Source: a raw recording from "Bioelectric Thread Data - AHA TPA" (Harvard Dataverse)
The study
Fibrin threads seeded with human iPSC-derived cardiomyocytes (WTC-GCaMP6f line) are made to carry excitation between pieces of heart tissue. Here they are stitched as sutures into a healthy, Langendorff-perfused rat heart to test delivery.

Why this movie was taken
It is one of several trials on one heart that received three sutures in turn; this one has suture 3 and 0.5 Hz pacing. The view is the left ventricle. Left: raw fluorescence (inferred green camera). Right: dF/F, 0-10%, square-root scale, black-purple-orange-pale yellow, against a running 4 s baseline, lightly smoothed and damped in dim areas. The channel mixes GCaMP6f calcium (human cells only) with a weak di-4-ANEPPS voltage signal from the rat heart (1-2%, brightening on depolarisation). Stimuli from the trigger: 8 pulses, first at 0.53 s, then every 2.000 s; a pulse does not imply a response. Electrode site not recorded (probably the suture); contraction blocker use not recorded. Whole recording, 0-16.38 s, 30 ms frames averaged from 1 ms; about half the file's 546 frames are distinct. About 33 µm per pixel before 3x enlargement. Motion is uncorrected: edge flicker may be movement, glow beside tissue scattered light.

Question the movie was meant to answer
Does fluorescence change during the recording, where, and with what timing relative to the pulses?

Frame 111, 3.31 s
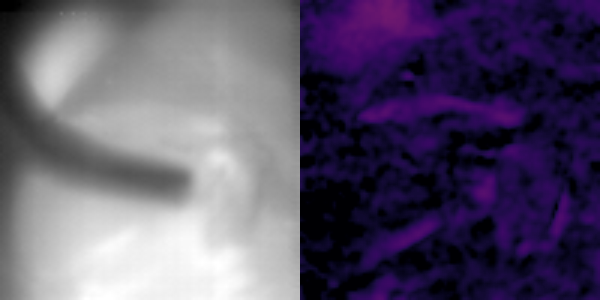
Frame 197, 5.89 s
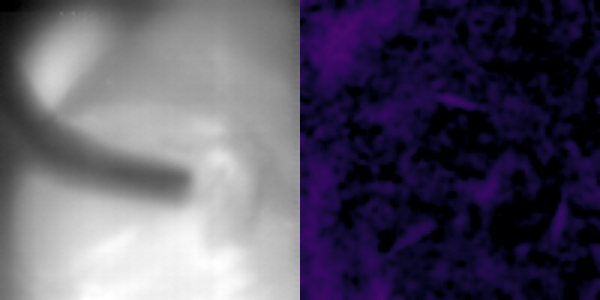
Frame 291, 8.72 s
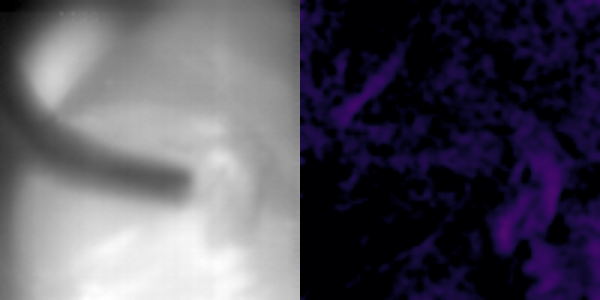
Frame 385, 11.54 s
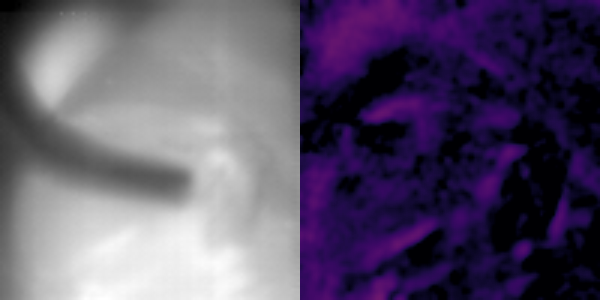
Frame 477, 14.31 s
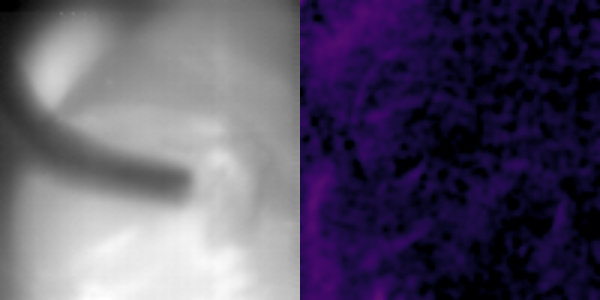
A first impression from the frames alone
Same suture, opposite selectivity: here each pulse excites the rat muscle but not visibly the human graft. All eight pulses are followed by a broad host depolarisation starting in the pulse's own frame. The fold shows only the brief host flash and movement, with raw brightness never more than about 0.25% above its pre-pulse level at 0.12-0.39 s. According to my summary, recordings 020 and 021 of the same suture, after the electrode moved, show the reverse: about a 20% graft transient after every pulse while the host keeps an almost regular rhythm. If both hold, excitation failed to pass readily in either direction, which matters for a thread meant to carry excitation. Two cautions apply. The graft may be unable to follow a host beating at about 3 Hz, so missing host-to-graft transients do not prove missing junctions. Very weak transients could also hide under the movement.

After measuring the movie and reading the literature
Pulses drive either rat muscle or human graft
In one rat heart, 8 of 8 pulses made the heart beat early with the electrode in one place and no human-cell signal appeared; after it was moved, 32 of 32 pulses in three recordings fired human cells beside its tip without one early heartbeat, but the fold watched in the first recording was never shown to contain those human cells.

Two things cannot be tested here: where the electrode touched, and whether the fold in 019 holds human cells. The cause of what follows is therefore inferred, from one heart.

A thread meant to carry excitation must pass it into and out of heart muscle. In 019, 8 of 8 pulses excite the rat heart. Each arrives 84-235 ms after a host beat, evokes a beat at once and delays the next to about 0.45 s instead of 0.33 s. Shifted windows catch such a beat 0.7% of the time. One of the eight was added by hand. The signal appears first below the rod tip. The fold shows only the flash shared with host muscle; a human calcium waveform fits at 0.015-0.064% while an injected 0.2% is recovered. The largest value is about 2.8 sd above its null, so a trace signal under 0.1% is not excluded.

After the move the picture reverses. In 020, 021 and 023, 32 of 32 pulses brighten a patch beside the new tip position by 52-61%, about 50 ms after the pulse. None has an early host beat within 600 ms (0 of 32). Only 23 of those pulses fall where the host could respond, and just one of them is in 021. In the other direction, 32 graft onsets are all pulse-timed against 146 host beats. Because the graft follows 1 Hz fully, a coupled graft should answer a 3 Hz host at 2:1 or 3:1. It does not, which weakens the slow-graft caution. The 2 Hz trial, 027, is inconclusive: pulses and host beats are nearly commensurate, and 1 of 33 pulses has an early host beat, near the 2.9% of shifted windows.

The weak link is 'same suture'. The patch of 020 lies about 20 pixels right of the 019 fold and is not recognisable in 018 or 019. In 020 the former fold area shows only the 0.4-0.7% glow also seen on plain host. The rod may have dragged a suture tail, or the fold may be host tissue or bare thread; the record warns of cell shearing. So 019 alone cannot prove that an excited host failed to drive human cells.

The plain account is local electrode contact plus no detectable coupling in these trials. Thirty-millisecond averaging, gamma or the dF/F baseline could not create it: the host step is visible in raw 8-bit values. The nearest paper, PMC12477673, already finds no gap-junction evidence and only intermittent entrainment in acutely implanted human tissue; another reports coupling by 30 minutes. What remains new is a directly paced graft that never reset its host, in one heart.

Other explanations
1. The 019 fold is host tissue or cell-free thread bunched by the rod, so its silence says nothing about human cells (about 60%; compatible with the main explanation). For: in 020 the former fold area shows 0.4-0.7%, like control host at 0.6%, i.e. scattered light, while the responding patch lies about 20 px to the right and is not recognisable in 018 or 019; the heart moved only about 2 px. Against: the rod may have dragged the suture tail; bright spots near the fold could be suture.
2. Viable human cells in the 019 fold not reached by current (about 25%). Cannot be separated from 1.
3. Graft too slow for a 3 Hz host (under 10% as sole cause): follows 1 Hz 16/16 and part of 2 Hz, yet no 2:1 or 3:1 response to host.
4. Missed weak transients in 019 (under 5% above about 0.2%): injection test, a check.
5. Host beats in 019 by coincidence or stimulus artefact (under 1%): 8/8 against 0.7% in shifted windows, and all reset the rhythm.
6. Weak or distance-limited field coupling that needs other conditions: not excluded.
Processing: 30 ms averaging limits latency and could hide one-frame events, but not a 50% transient or a 120 ms delay of the next beat. The host step is visible in uncorrected 8-bit raw values (about 1.1-1.7 levels), so neither the dF/F baseline nor gamma makes it.

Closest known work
Nearest: PMC12477673 (opened), human engineered tissues put acutely into Langendorff rabbit hearts. Same: first hours, calcium readout, fast host, slow graft, no sign of functional gap junctions. Differs: spontaneous grafts, intermittent entrainment (5/6 contracting hearts, 1/9 blocked), a modelled field effect failing at a 100 µm gap. Left as new here: a graft excited directly by pulses, without host reset, in one rat heart with a sutured thread; I saw no such graft-to-host pacing test in the passages read.
PMC4498815 (opened): human ESC-derived patches on rat hearts uncoupled (6 of 6 detected) at 4 weeks, injected grafts 1:1; GCaMP3; paced through host only.
PMC10299342 (opened): rat cells on nanofibres on rat hearts reported synchronised by 30 min, the opposite outcome; mechanical linkage not excluded.
PMC12787915 (opened): cells on fibres over a monolayer, unsynchronised at first, about 46% transmission at 3 h.
PMC6004416 (opened): fibrin microthreads with human cardiomyocytes, culture only.

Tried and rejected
Motion correction revealed no hidden fold transient. A whole-field waveform fit found no other responding site in 019 away from the dim corner. The weak fold-body fit (0.064%, about 2.8 sd) was not taken as a transient because it is under 0.1% and pulse-locked motion could give it; that origin is not proven. Early host beats without a matching pulse: 019 at 2.11 s, 020 at 5.78 s, 023 at 12.22 s (0.655 s after a pulse), and four short intervals in 027 at 14.8-15.4 s, possibly ectopics or double detection. Second spot (82,40) in 027: two large events 0.06 s after main-graft onsets, perhaps spread within the thread; only 2 events, not pursued. Its slow humps in 020-023 follow the main graft and may be scattered light. Checks found nothing closer.

